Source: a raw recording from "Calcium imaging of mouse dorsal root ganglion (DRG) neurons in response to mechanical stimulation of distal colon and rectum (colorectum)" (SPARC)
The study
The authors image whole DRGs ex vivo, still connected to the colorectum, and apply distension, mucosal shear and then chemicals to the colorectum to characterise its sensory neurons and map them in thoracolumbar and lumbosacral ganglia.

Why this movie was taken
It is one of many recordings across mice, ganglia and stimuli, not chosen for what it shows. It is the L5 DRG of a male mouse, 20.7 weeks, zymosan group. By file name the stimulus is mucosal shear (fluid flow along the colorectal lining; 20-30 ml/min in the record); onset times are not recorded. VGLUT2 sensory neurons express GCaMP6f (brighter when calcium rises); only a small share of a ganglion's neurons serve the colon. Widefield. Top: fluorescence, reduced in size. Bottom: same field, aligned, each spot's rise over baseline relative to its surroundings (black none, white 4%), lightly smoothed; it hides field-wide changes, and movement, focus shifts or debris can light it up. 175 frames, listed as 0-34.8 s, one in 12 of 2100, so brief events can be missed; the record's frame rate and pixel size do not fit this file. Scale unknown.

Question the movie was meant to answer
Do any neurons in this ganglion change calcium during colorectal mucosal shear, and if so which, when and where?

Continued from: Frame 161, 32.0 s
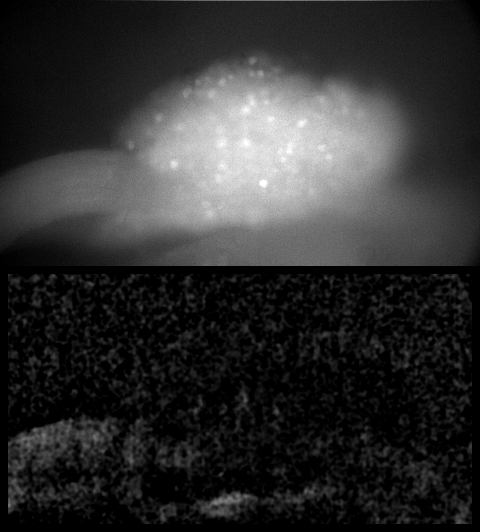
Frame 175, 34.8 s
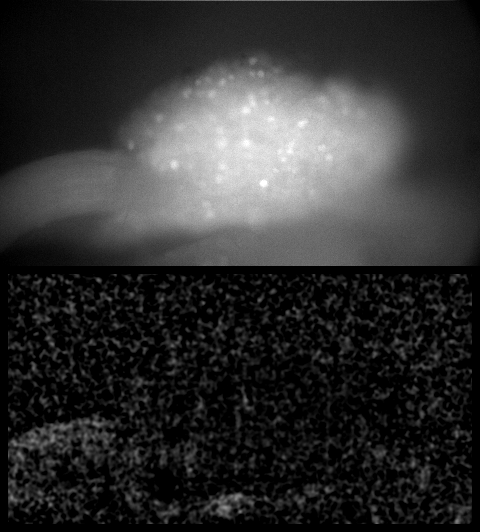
The ganglion's neurons end the recording quiet and mechanically settled. The weak rise at the recurrent lower site fades by about 32.6 s. From then to 34.8 s no soma fills with calcium, and the junction with the nerve or root is not disturbed again. The faint mid-ganglion arcs keep their places because the tissue rests slightly offset beneath specks in the optics. The elevations over the nerve and lower tissue edge persist with the field's recovered light. A few somata look slightly crisper by 34.8 s without a matching rise, so a small focus change is likelier than firing. The coarser grain at 34.8 s also covers cell-free background, so it is noise.

Across the movie, no neuron can be assigned a shear response. Two small lower-ganglion sites did brighten. One recurred near 1.6, 4.0, 6.0, 8.2 and 15.6 s, which looks spontaneous; the other rose once, from 14.2 to 16.4 s. Neither matched a distinct soma. Sparse colonic innervation of L5 could explain so few events; in earlier recordings it held only 7 of 791 colorectal afferents, and none of the seven was of a shear-sensitive class [PMC6513768]. Weak, buried or very brief responses could still be missed.

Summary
Sensory neurons in this L5 ganglion send one axon branch to the periphery and one to the spinal cord. If shear opens mechanically gated channels in a colorectal ending, spikes can reach the soma, admit calcium and brighten GCaMP6f. Here dozens of distinct somata kept a steady brightness. Two small sites in the lower ganglion, slightly narrower than most somata, did brighten. One recurred near 1.6, 4.0, 6.0, 8.2 and 15.6 s, with weaker rises near 10.4 and 31-32 s. The other rose once, from 14.2 to 16.4 s, to about 5% above its surroundings.

The main events were mechanical and optical. The junction with the nerve or root was disturbed near 4.8, 9.4, 10.4, 16.6, 18.6-19.0 and 27.2-28.0 s. The whole ganglion jumped by two-thirds of a soma width at 19.4 s, stayed displaced, and returned at 26.6 s. The field dimmed in steps from 8.2 to 9.8 s and recovered at 27.4-27.8 s; the elevations over the nerve and lower edge followed this light more closely than tissue position. The mid-ganglion crescents were specks fixed in the optics, not somata.

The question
The movie answers this only partly. Onset is not recorded, but shear was probably applied from about 5 to 27 s. A small tissue step near 5 s occurs in every recording of this ganglion compared, and in a second shear recording a large pull and dimming also end at 26.6-27.8 s. Two distension recordings show neither on this scale. The recurrent site was already active before 5 s and also fired during distension, including between apparent pressure steps, so it is probably a spontaneously active neuron. The 14.2-16.4 s site is the only candidate for a shear response. It rose during the likely flow while the tissue was still, but only once, and not in the shear recording of another focal layer. No other soma-sized spot showed a comparable rise. This fits earlier work, where L5 held 7 of 791 colorectal afferents, all high-threshold muscular and none of a shear-sensitive class [PMC6513768]. Motion, burial or the one-in-12 sampling could hide responses, so it does not prove that L5 lacks them.

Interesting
1. The junction was disturbed repeatedly, with a thin dark line returning to the same place (9.4, 16.6, 19.0, 27.4 s), and the large pull accompanied shear rather than distension. Flow may tug a fold or film, or change the fluid level. Colon contraction is less likely if the bath contained nifedipine, as in the earlier preparation [PMC6513768]. I am confident the disturbance is mechanical or optical, but unsure of the cause. Stopping flow, or running it with the colon disconnected, while filming the bath surface would separate these.

2. The recurrent site brightened about every 2 s from 1.6 to 8.2 s. Intrinsic bursting, perhaps promoted by zymosan, or input from non-colonic tissue could drive it. I am fairly confident it is a real, fixed calcium source, less so of its identity or rhythm. Full-rate confocal imaging, saline controls and lidocaine on the nerve, which silences spontaneous firing arising in an inflamed periphery [PMC11017743], would test this.

3. A few somata stayed much brighter than their neighbours throughout. They may express more reporter, hold higher resting calcium or lie nearer the surface. The difference is clear, its cause is not. Calcium-insensitive excitation, calibration with ionomycin and EGTA, and depth imaging would tell.

